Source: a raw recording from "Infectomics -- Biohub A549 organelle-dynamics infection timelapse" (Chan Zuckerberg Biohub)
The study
Live A549 human lung adenocarcinoma cells carrying a fluorescent organelle reporter were filmed in 3D over time on Mantis, a label-free and light-sheet microscope. With this marker there are uninfected controls (12 fields), Dengue virus at MOI 5 (12 fields) and Zika virus at MOI 5 (6 fields).

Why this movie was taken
It is one of the Zika fields, all from well C2, in a systematic collection; nobody chose it for what it shows. Top: fluorescence, green = SEC61B (endoplasmic reticulum). Bottom: label-free phase of the same field, one plane. The listed viral sensor (magenta) shows only background in this well, so no channel reports which cells are infected. 50 frames, 30 min apart, 4 to 28.5 h after infection (taking the archive's 'hours post perturbation' as the first frame); 0.170 µm per pixel. Frames 1, 9-12, 14-15, 17 and 43-44 are empty (black). Fluorescence is a projection that may miss part of the cells' depth, shown at fixed contrast with gamma 0.7; bright parts can saturate. Bleaching, drift and focus are uncorrected. Fields of one well may overlap, so they are not independent replicates.

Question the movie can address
Do the ER signal and the cells' appearance change over this period after Zika virus was added, and if so how and when?

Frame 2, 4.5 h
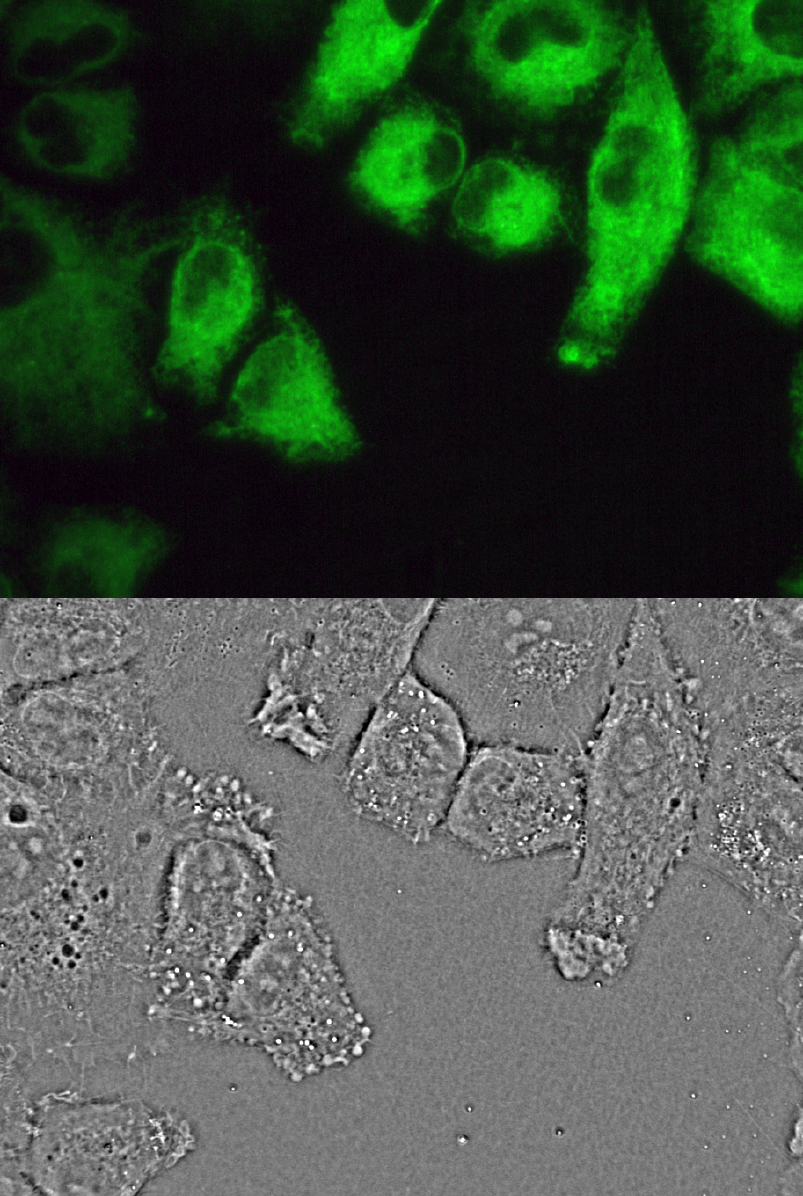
These A549 cells are lung epithelial tumour cells whose endoplasmic reticulum is marked by SEC61B, a subunit of the channel that feeds new proteins into the ER. The ER is one continuous membrane: the reporter outlines the nuclear envelope as a thin rim, is densest beside the nucleus and thins into a lacy network toward the edge. Zika virus depends on this organelle. In other work, its RNA is translated at the ER, its proteins fold ER membrane into replication compartments, often gathered beside the nucleus, and new particles bud into the lumen. The movie asks whether such remodelling, or cell damage, becomes visible.

At 4.5 h any infected cell is probably still between entry and early translation, and nothing here identifies which cells those are. The cells look viable: they are attached and spread around open substrate, with intact nuclei. The elongated cell extends into the gap with a ruffled tip, probably its leading edge, where SEC61B is locally bright, perhaps because the folded tip is thick. Two small neighbours already pack ER to one side of the nucleus, so that asymmetry alone cannot later be read as infection. Reporter brightness varies widely between cells, probably through expression and thickness, so each cell is best compared with itself.

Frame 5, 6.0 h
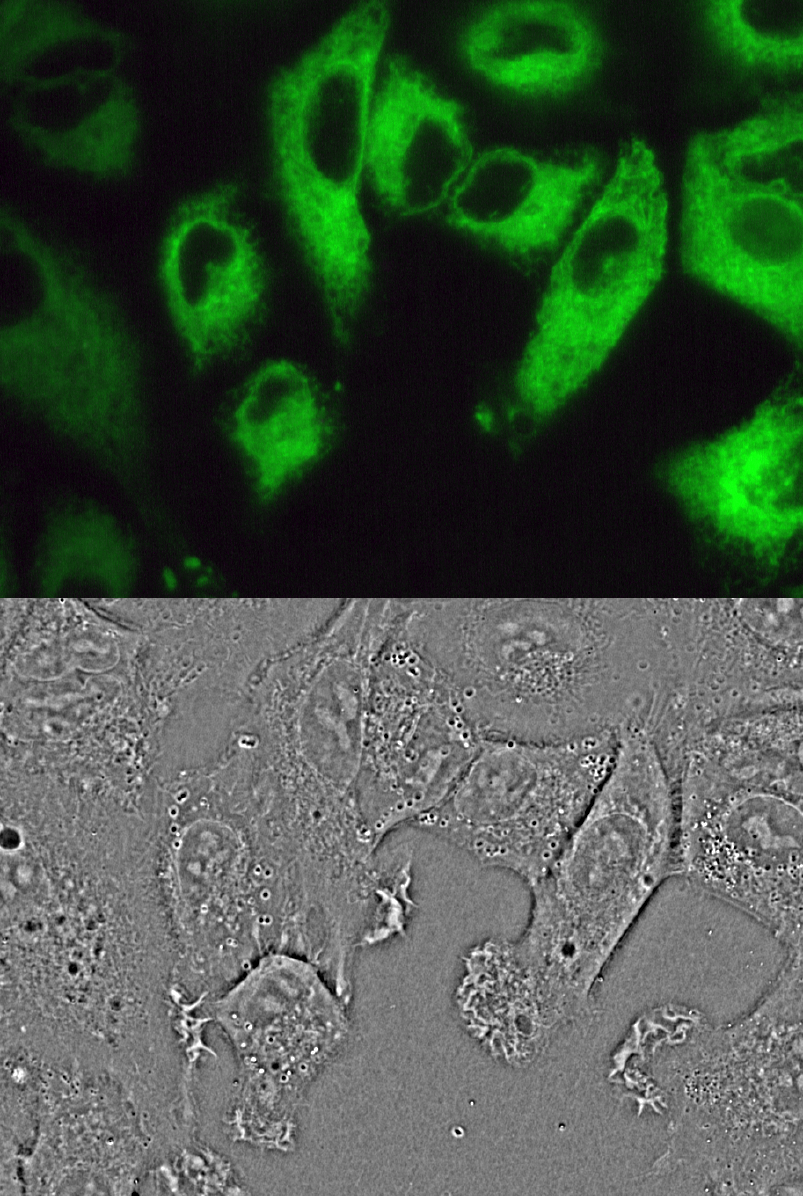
These cells are still motile and polarised, and they are closing the gap. The elongated cell's nucleus advances roughly 10 µm behind its ruffle while its rear tip retracts. The cell above the gap crawls in alongside the small pair, and another enters from the far side behind its own ruffle. Ruffling generally reflects actin polymerisation at the leading edge. The ER follows the cell bodies but mostly lags behind these thin fronts.

The entering cell already carries the densest SEC61B in view, in a crescent against its nucleus, by 5.5 to 6.0 h. This is early for Zika replication membranes, so it is probably a feature the cell brought with it and needs following.

SEC61B spots at the elongated cell's tip break up, nearly disappear by 5.5 h and partly return. Similar spots appear in one other ruffle but not in all, so thick folds are an incomplete explanation; ER pushed into them is possible. At 5.5 h a round, ER-excluding body lies behind the front, dark in phase as a fluid-filled vacuole would be, perhaps a macropinosome.

Nuclear hollows look clearer in several cells at once, probably partly from changed focus. I see no death attributable to Zika.

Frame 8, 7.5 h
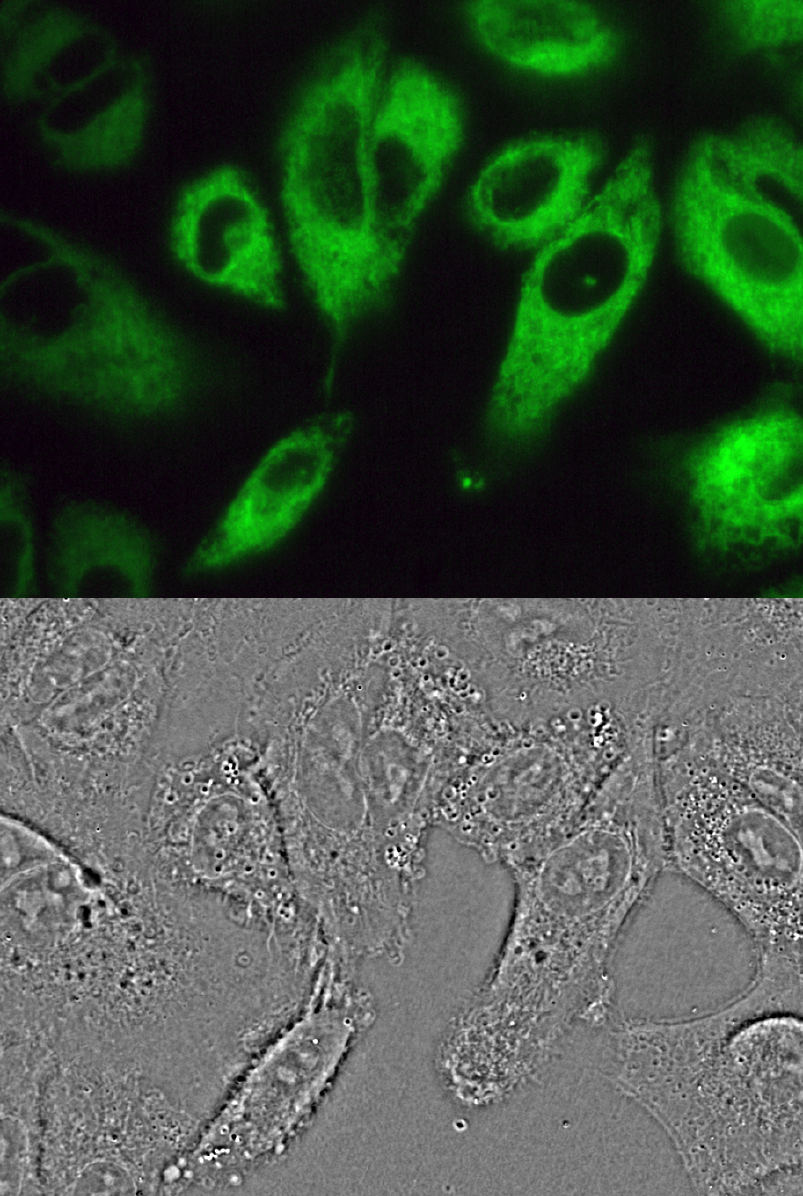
The cells keep rearranging, now by making and stretching contacts. The small cell below the tall one elongates and moves about 10 µm away, trailing phase-visible strands. By 7.5 h a thin ER thread from the tall cell follows these strands, so ER is probably being drawn into a stretched adhesive process. Across the gap, the opposing cell's front reaches the elongated cell, leaving a small, smooth-edged pocket; its ruffle then fades, as contact inhibition could cause.

The elongated cell's front is cyclic: its ruffle gives way to fine spikes at 7.0 h, then a blunt lobe pushes out. SEC61B spots at the tip are missing at 7.0 h and return, but every cell loses its thin marginal ER in that frame, and uninfected fields dim at the same time, so a higher focal plane may hide them. Several phase-dark bodies sit in ER holes at 6.5 h, lie farther behind the front, and have shrunk by 7.5 h, supporting macropinosomes.

The spot within its nuclear hollow may be a nuclear-envelope fold or overlying ER. The cell that entered the gap keeps its dense juxtanuclear SEC61B. I see no sustained, field-wide ER remodelling or death.

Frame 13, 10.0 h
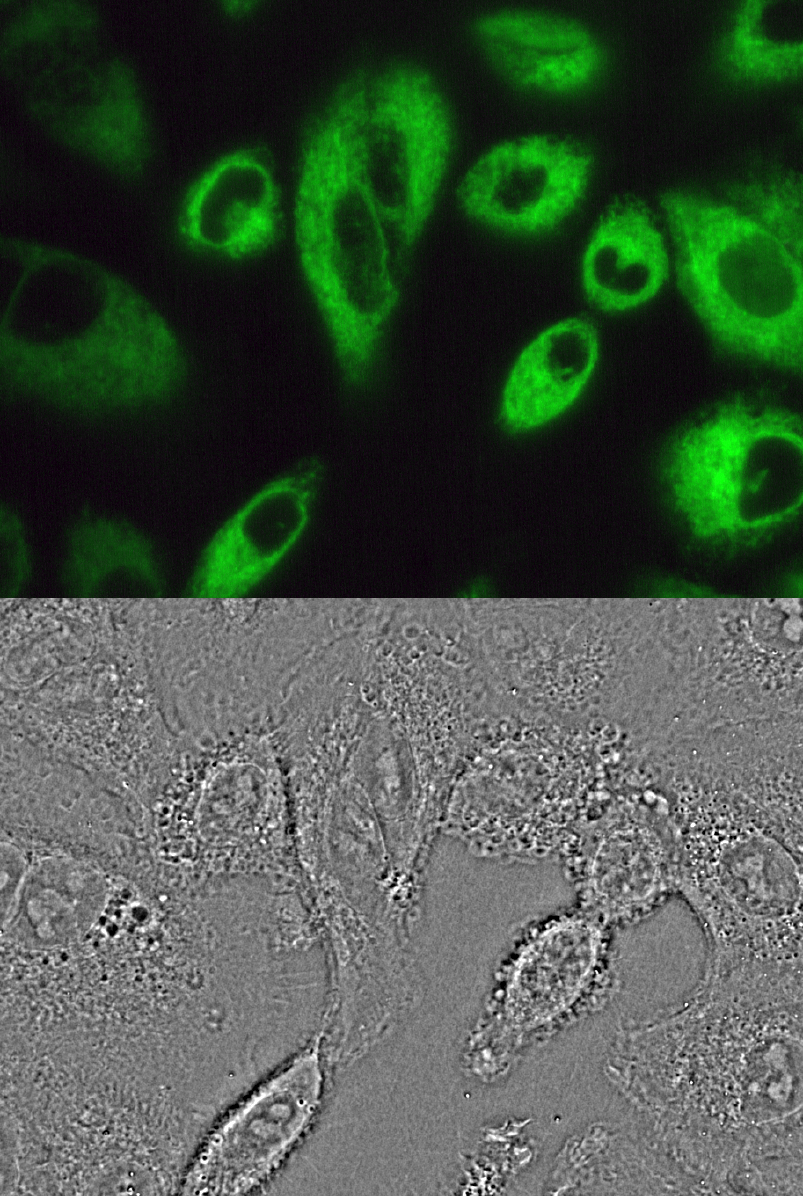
The elongated cell has most likely divided in the unrecorded 2.5 h: where it lay, two compact cells now sit end to end, each with one nucleus smaller than the parent's, apparently still touching at a narrow junction. Rounding, chromosome separation and cytokinesis were not seen, so a neighbour moving in remains possible, but the pairing and small nuclei favour division. Both cells have inherited ER and a nuclear rim. The lower one packs SEC61B toward its gap-facing end; the upper one's nucleus is indented by an ER-rich lobe. In other work, Zika replication sites can indent nuclei, but freshly divided cells can look like this too, so it is weak evidence of infection.

The parent's ruffled front is gone, and the pocket it closed off has reopened into the gap. The tall cell's ER thread is no longer visible, though phase still shows its thin process reaching the lower cell. I see no death or shared ER change.

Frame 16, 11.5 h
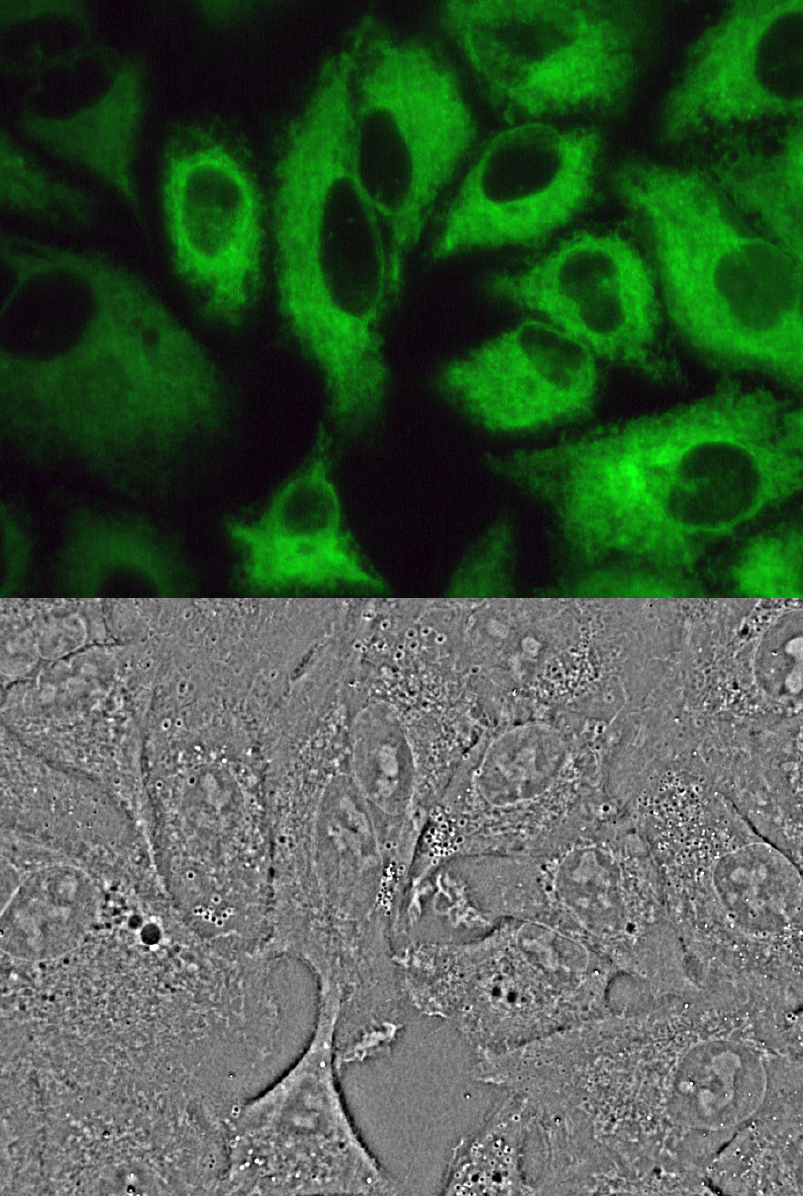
The cells beside the gap re-spread during this largely unrecorded interval. The compact pair has flattened and sends broad fronts toward the tall cell, the cell above them flattens, and the spindle-shaped one at the far end of the gap widens into a triangle. Ruffles are back in the gap, so actin-driven protrusion is active. Joint flattening of the pair fits daughters re-adhering after division.

ER also opens into a lacy sheet and nuclear outlines enlarge in nearly every cell, but phase shows most of these cells already spread at 10.0 h. A lower focal plane that now catches their thin basal ER therefore explains most of this change, with real spreading limited to the cells around the gap. The upper cell's deep nuclear indentation is now only shallow, which argues against a stable replication site, although it may be cut at another height.

A large phase-dark body in the dim cell now sits in an ER hole, probably a vacuole. The cell that entered from the far side has spread along the gap's edge and keeps the dense SEC61B patch beside its nucleus that it has carried since 5.5 h, worth following but not diagnostic of Zika.

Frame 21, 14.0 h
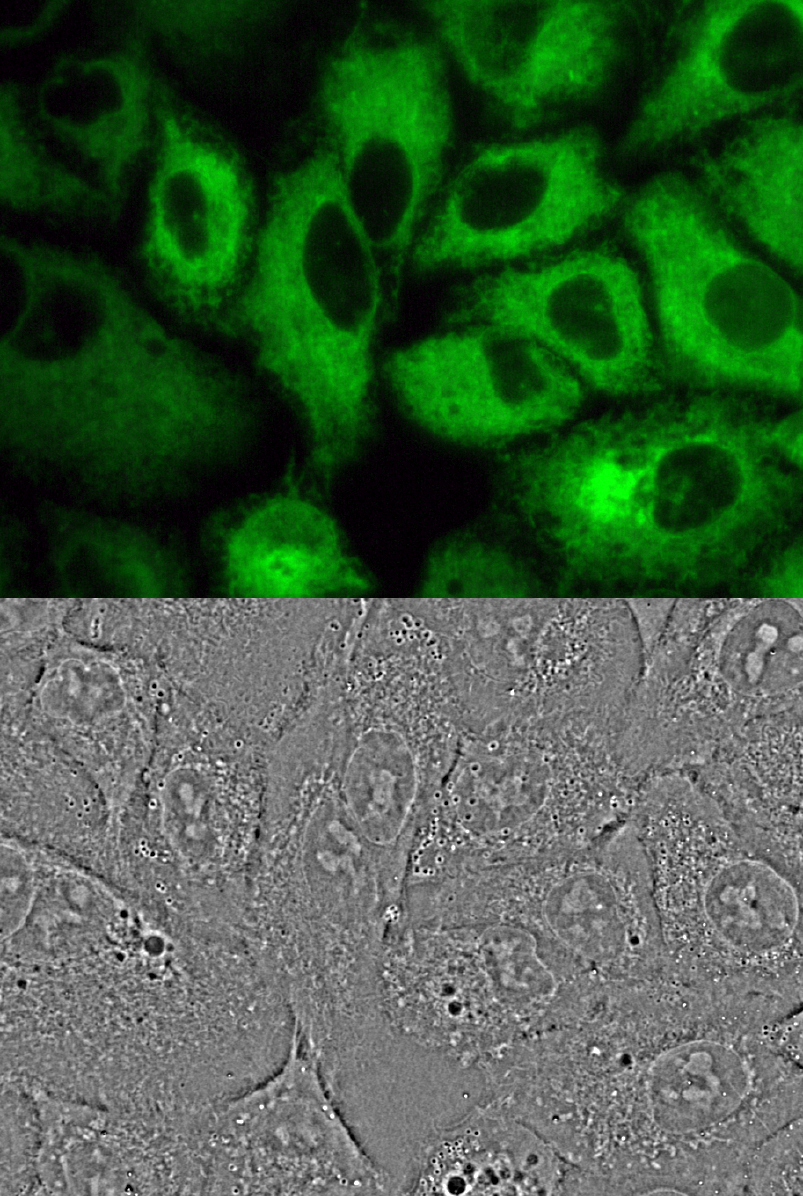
One cell is tightening an ER gathering that it already had: in the cell at the gap's edge, the broad SEC61B crescent carried since 5.5 h becomes a compact patch by 14.0 h, rising from about 3.7 to 4.2 times the cell's typical ER signal between 11.5 and 14.0 h, while the ER around it opens into a sparse network. The patch reaches the top of the display range, so its true rise may be larger. This looks like redistribution within the cell, since brightness does not rise across its neighbours. The position fits a Zika replication site, but in other cells those perinuclear ER clusters rise from about 16 h and converge from scattered clusters (PMC10754076), whereas this gathering was present much earlier. ER drawn toward the centrosome, or local thickening, could look the same. The cell stays flat and attached, with an intact nucleus. The spindle-shaped cell develops a smaller bright juxtanuclear focus from about 13 h, so this may not be unique.

Most other cells keep an even ER. The compact pair spreads against the tall cell, and the ruffle between them is gone by 12.5 h, consistent with contact inhibition. The upper cell's nuclear notch relaxes to a smooth oval, as mechanical deformation would. Phase-dark vacuoles enlarge in the lower cell.

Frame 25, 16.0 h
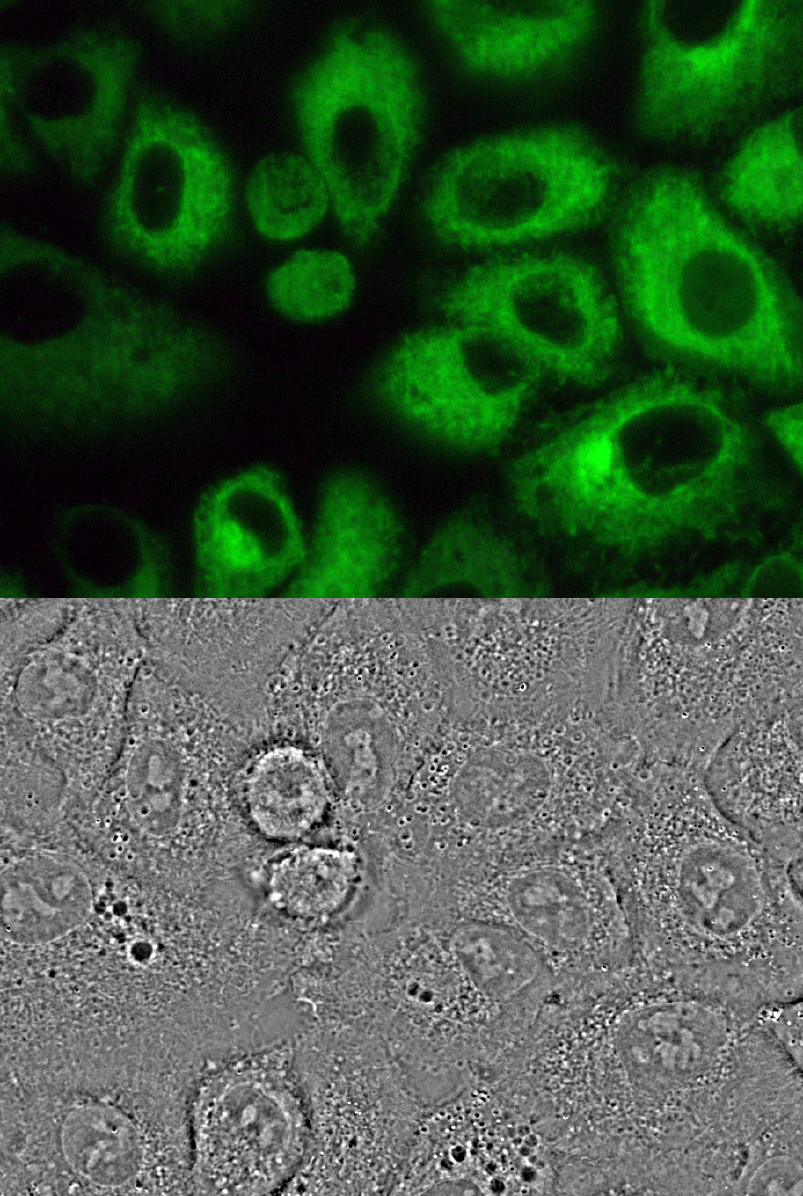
The tall cell beside the compact pair divides, so it can still complete the cell cycle about 16 h after virus was added. At 15.0 h it is flat with an intact nuclear hollow. By 15.5 h it has pulled in its edges and SEC61B crosses the former nuclear area, consistent with nuclear-envelope breakdown. At 16.0 h two similar, phase-bright rounded cells replace it, both holding ER; paired apoptotic bodies are less likely, and re-spreading would settle it. This division leaves its infection status open.

The flagged cell keeps its dense SEC61B patch, now tighter against the nucleus. The spindle-shaped cell's focus grows into a lobe pressing into its nucleus, but this cell also retracts its process and rounds up, so contraction may contribute. Two such cells strengthen the case for ER gathering, not specifically for Zika.

Another cell ruffles into the gap from 14.5 h, its ER following by 15.5 h. Softer cell edges at 16.0 h probably reflect focus.

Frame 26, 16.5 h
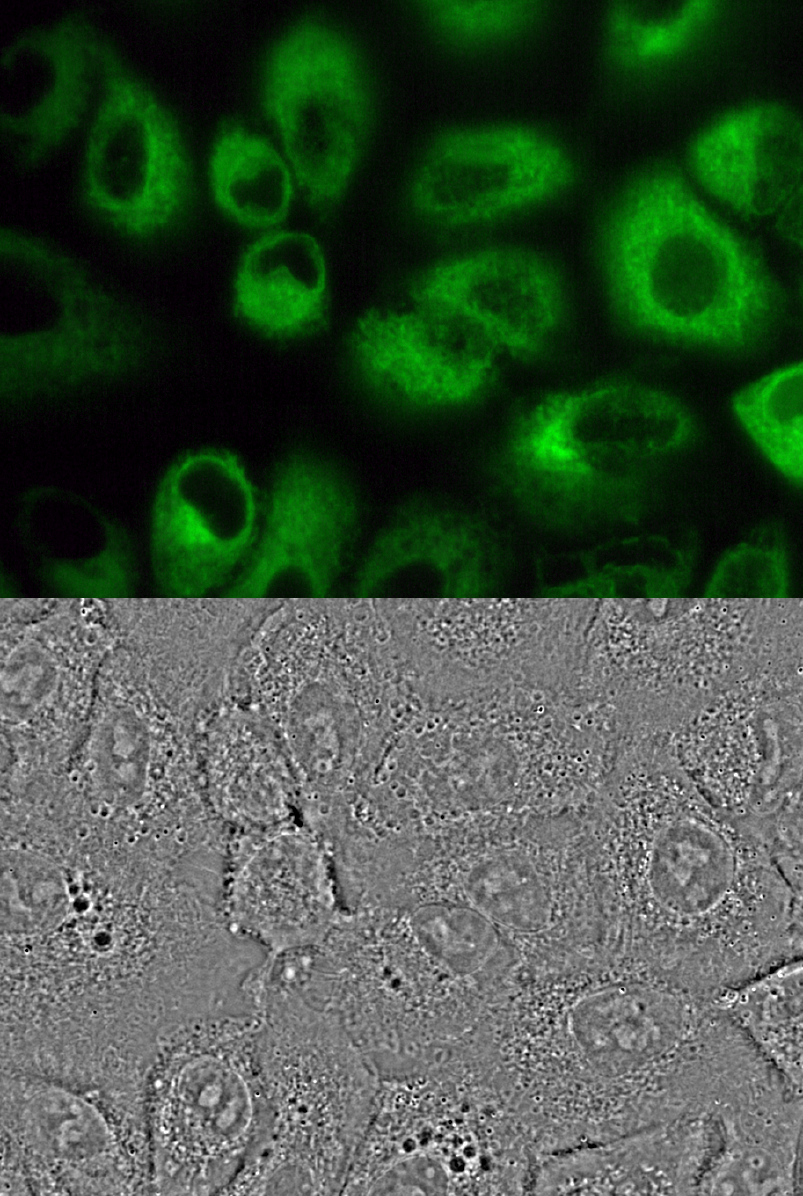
The two rounded cells are exiting mitosis as living daughters, which rules out the apoptotic-body alternative. At 16.0 h SEC61B filled most of each cell; by 16.5 h each has a clear ER-free nuclear hollow with a rim, so ER membrane has probably re-formed the envelope around decondensing chromosomes. Both cells have lost most of their bright, rounded phase contrast and widened, as mitotic rounding relaxes and adhesion returns. They still meet at a narrow junction, where a midbody may persist, though it is not resolved.

Both new nuclei are notched by an ER-rich lobe. The same shape in the compact pair at 10.0 h therefore fits recent division, and nuclear indentation is weak evidence for Zika.

The flagged cell's juxtanuclear patch persists but looks broader and looser. ER also veils several nuclei whose phase outlines remain intact, and uninfected fields dim over the same interval, so a focus shift explains this better than dispersal.

